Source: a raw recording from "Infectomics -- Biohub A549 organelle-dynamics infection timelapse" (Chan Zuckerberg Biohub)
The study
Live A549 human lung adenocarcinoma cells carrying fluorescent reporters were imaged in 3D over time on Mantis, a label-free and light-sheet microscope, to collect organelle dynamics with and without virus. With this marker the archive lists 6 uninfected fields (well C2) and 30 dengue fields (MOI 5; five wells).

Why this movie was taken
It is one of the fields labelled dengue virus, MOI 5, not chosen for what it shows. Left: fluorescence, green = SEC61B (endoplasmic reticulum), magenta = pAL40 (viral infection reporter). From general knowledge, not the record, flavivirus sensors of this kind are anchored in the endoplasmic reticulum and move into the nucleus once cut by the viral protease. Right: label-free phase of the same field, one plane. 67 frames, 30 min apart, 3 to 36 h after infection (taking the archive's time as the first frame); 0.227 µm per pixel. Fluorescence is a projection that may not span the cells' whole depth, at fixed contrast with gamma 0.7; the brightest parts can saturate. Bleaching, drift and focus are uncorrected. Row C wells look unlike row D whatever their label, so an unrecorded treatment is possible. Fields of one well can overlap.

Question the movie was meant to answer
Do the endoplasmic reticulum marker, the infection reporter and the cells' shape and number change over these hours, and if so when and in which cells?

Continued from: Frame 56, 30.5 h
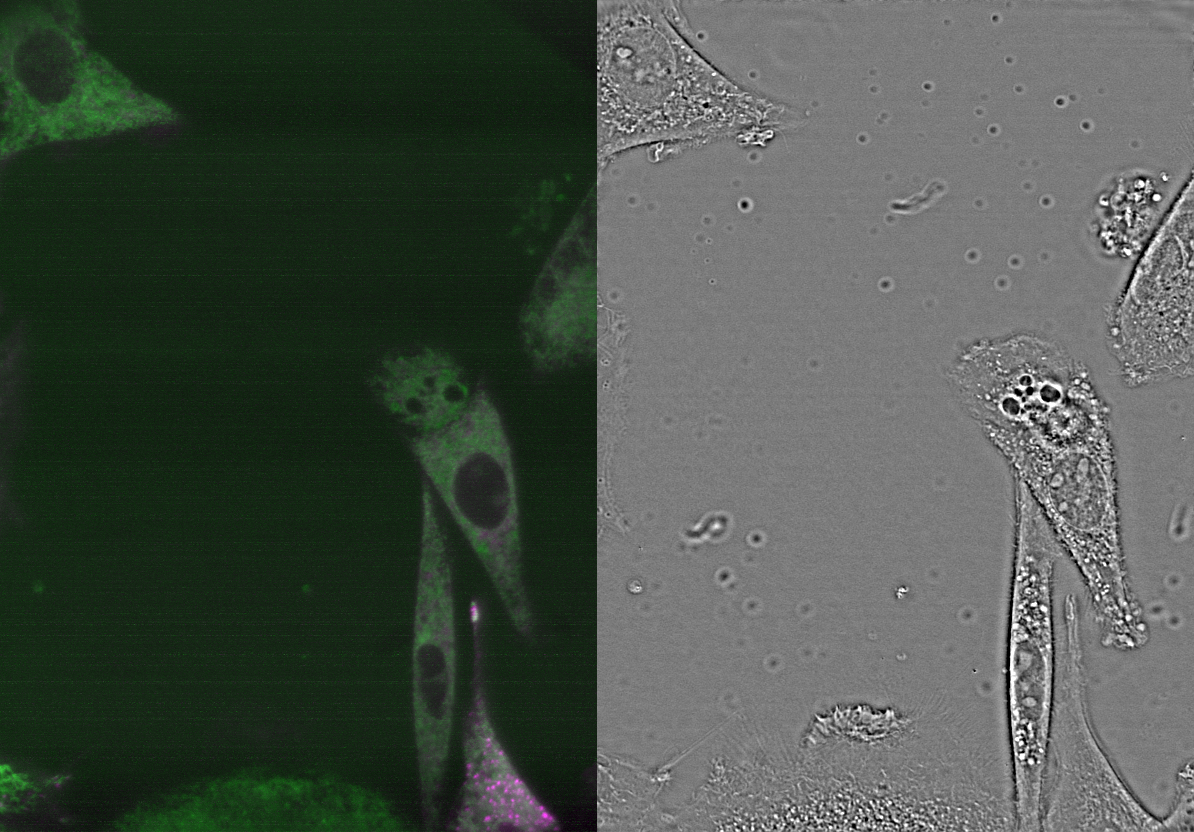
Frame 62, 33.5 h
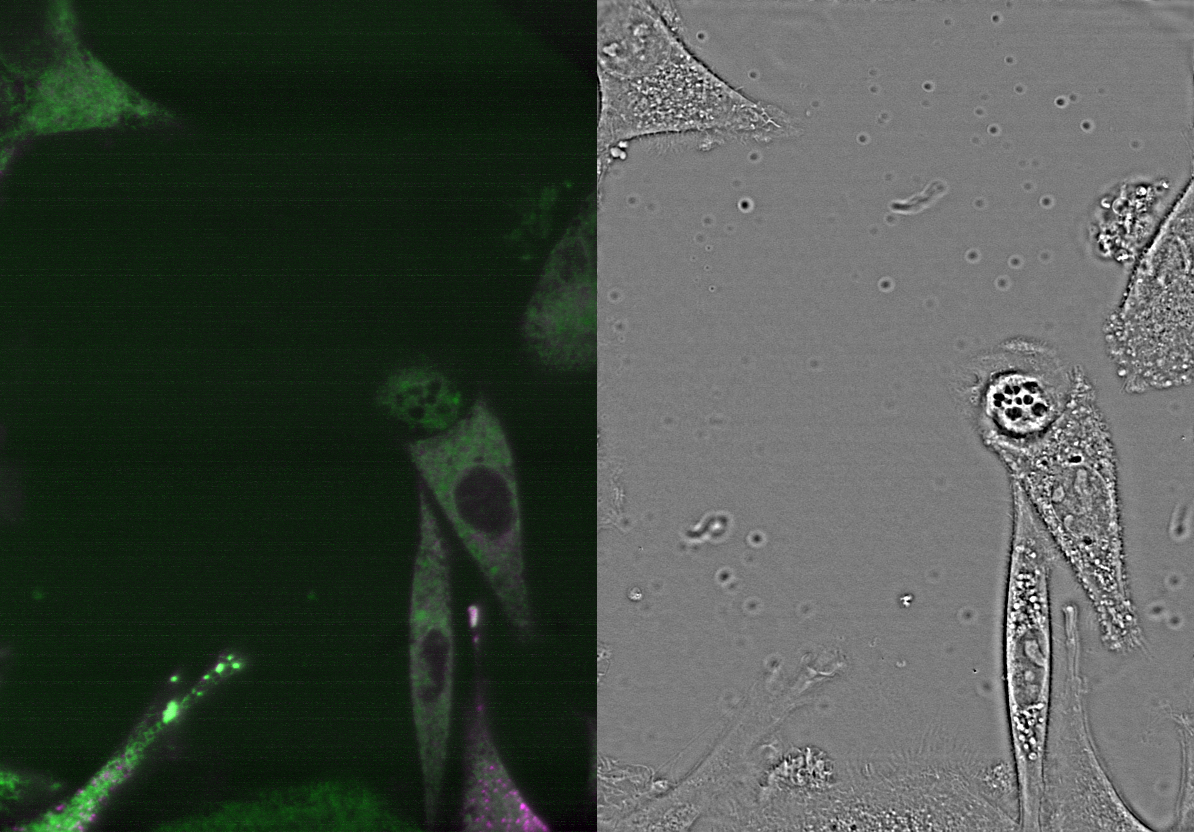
A cell at the lower left sends a long process over or along the broad cell's thin margin. Like the earlier fronts it starts ER-poor: at 32.5 h it is a faint, sensor-bearing process with one bright SEC61B globule near its tip. It advances about 30 µm in the next hour, carrying more globules, and only then does a foamy ER network fill the shaft. The globules hold some sensor, but less relative to SEC61B than the ER behind. They could be clumped or whorled ER or SEC61B-rich degradative bodies. Similar globules tipped processes here at 6.5, 9.5, 13.5 and 29.5 h, and one does so in an uninfected field, so they do not indicate viral remodelling.

The upper cell reverses its recovery. From about 32 h its body compacts into a sharp round dome crowded with vacuoles, the largest giving way to several smaller ones, while a thin lamella persists. SEC61B is now falling too, and sensor remains disproportionately low, so early decline is plausible; death is not shown. The sharp outline I described as dissolving has therefore returned.

The neighbour's nuclear SEC61B line fades by 32 h, supporting a transient fold. The stalled bulb still makes no progress, consistent with a tail. Visible nuclei show no sensor rise.

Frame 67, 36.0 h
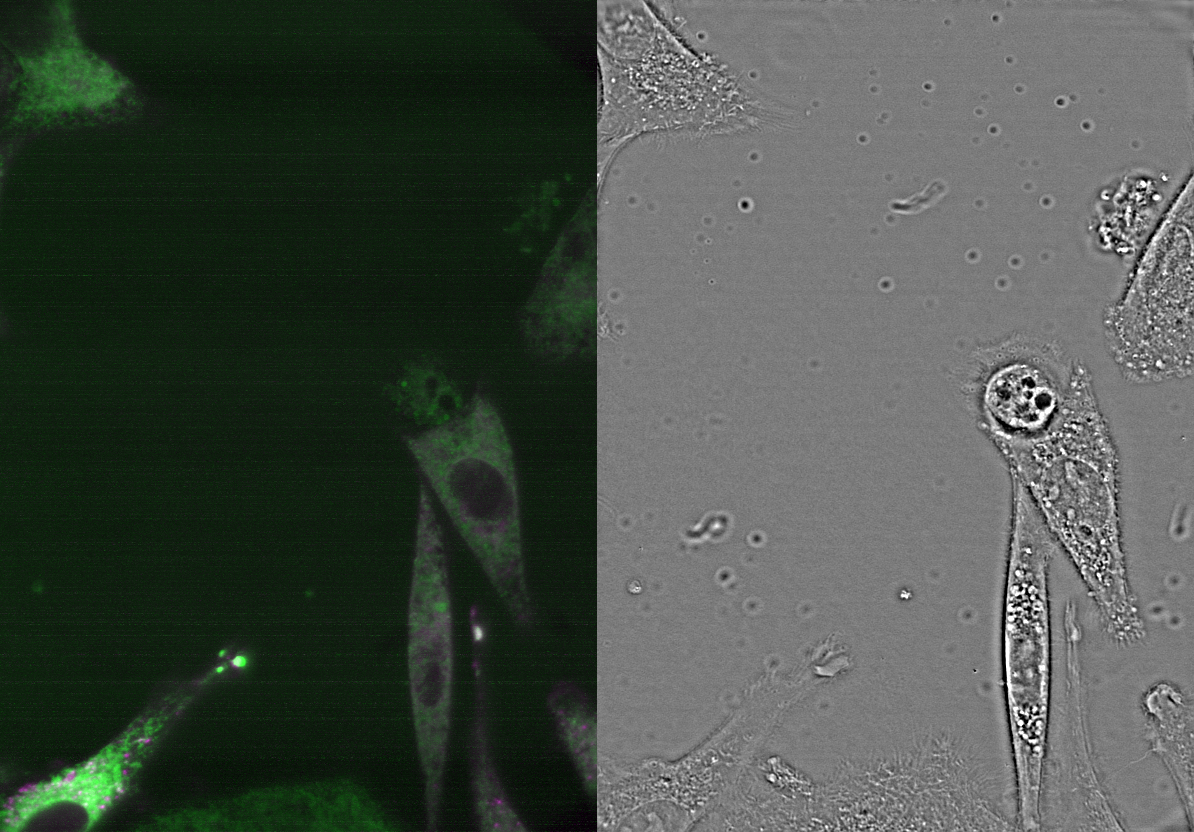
The lower-left cell loses its long process and builds another, so that advance was exploratory. Its SEC61B globules gather into a mass over 4 µm across near the tip by 34.5 h; by 35 h the ER-filled shaft has collapsed toward the body, leaving a fan of retraction fibres. A ruffling tip re-forms at 35.5 h with one globule, and a larger group occupies it by 36 h. Actomyosin retraction and renewed actin protrusion, with ER transport along microtubules, are plausible. Its nucleus, now partly visible, holds weak diffuse sensor comparable to the other nuclei, well below its cytoplasm.

The bulb-bearing cell's body withdraws as its stalk thins, strengthening the tail interpretation. The triangular cell ends with its tip pulled back to retraction fibres. In the domed upper cell, several vacuoles become fewer and larger, suggesting fusion; its sensor-to-SEC61B ratio is now below half its level before 23 h, yet it remains attached, with death unproven.

Through 36 h, no followed nucleus shows a sensor rise. In a dengue field of another well the same sensor crosses into many nuclei within the first day, so this absence argues against strong protease activity in the followed cells, though not against weak or unreported infection.

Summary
SEC61B marks an ER that the cytoskeleton continually reshapes as A549 cells crawl, contract and spread. Ruffling fronts usually start ER-poor and fill later, probably as tubules follow microtubules. The elongated pair brought its nuclei together (5.5–7 h), separated as two cells (8–10.5 h), then rejoined as the lower cell reversed (11–14 h). Blebbing was often reversible: the triangular cell alternated blebs with ruffles until about 20 h, then stayed spread, while the right-edge cell blebbed at 10.5 h and recovered. A small SEC61B-poor cell with coarse sensor puncta slid past that cell, rounded, and broke up from 12.5 h, probably by apoptosis; its remains persisted to 36 h. Vacuoles formed and changed in the broad, triangular and upper cells. The upper cell lost sensor selectively from about 24 h and compacted into a vacuole-filled dome from 32 h. Sensor was already diffuse in several nuclei at 3 h and only fell; both reporters dimmed in long-resident cells.

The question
Partly answered. ER distribution and cell shape clearly change, cell by cell rather than in one wave: compare the pair at 3, 7 and 12 h, the triangular cell at 12 and 21.5 h, and the upper cell at 21.5 and 36 h. The infection reporter shows no nuclear gain in any followed cell: the lower cell's nuclear sensor halves by 7 h and is about an eighth of its 3 h level by 36 h, and nuclear signal stays near half to two thirds of that just outside the nucleus. One uninfected C2 field shows the same ratio and a similar, smaller dimming, so bleaching probably contributes. In a dengue field of well D3 the ratio climbs from about 0.5 at 3 h to above 1 by 12.5 h, so the sensor can report. Strong protease activity is therefore unlikely in the sensor-bearing nuclei followed; weak or unreported infection is not excluded, and wells of rows C and D may differ in treatment. Number is unresolved: cells enter and leave, one probably dies at 12.5–14 h, and I saw no division. Edge blebbing also occurs in that uninfected field, so no change here can be assigned to dengue.

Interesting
1. The upper cell loses sensor much faster than SEC61B: their ratio is about 1 until 22.5 h, 0.5 at 30.5 h and 0.4 at 36 h, while the lower cell touching it stays near 0.9. The loss begins about 8 h before the dome. Leakage through a failing membrane or sensor degradation could explain it, perhaps as an early step toward death. The loss is clear, its cause is not, and focus may add to it after doming. A membrane-impermeant dye and a soluble inert fluorophore would test it.

2. Blebbing alternates with ruffling and spreading, notably in the triangular cell, sometimes within 30 min, until 20 h. Switching between contractility and actin protrusion could drive it. The alternation is clear; its cause is uncertain. Live actin and myosin reporters, ROCK inhibition and lower light doses, with and without virus, would separate explanations.

3. Bright SEC61B globules, with proportionally less sensor than nearby ER, ride at the tips of extending processes, most clearly in the lower-left cell (32.5–36 h) but also at 6.5, 9.5, 13.5 and 29.5 h, and in an uninfected field. They could be ER whorls from overexpression or ER-phagy bodies; viral remodelling is not needed. Lysosome and LC3 markers and correlative electron microscopy would identify them.

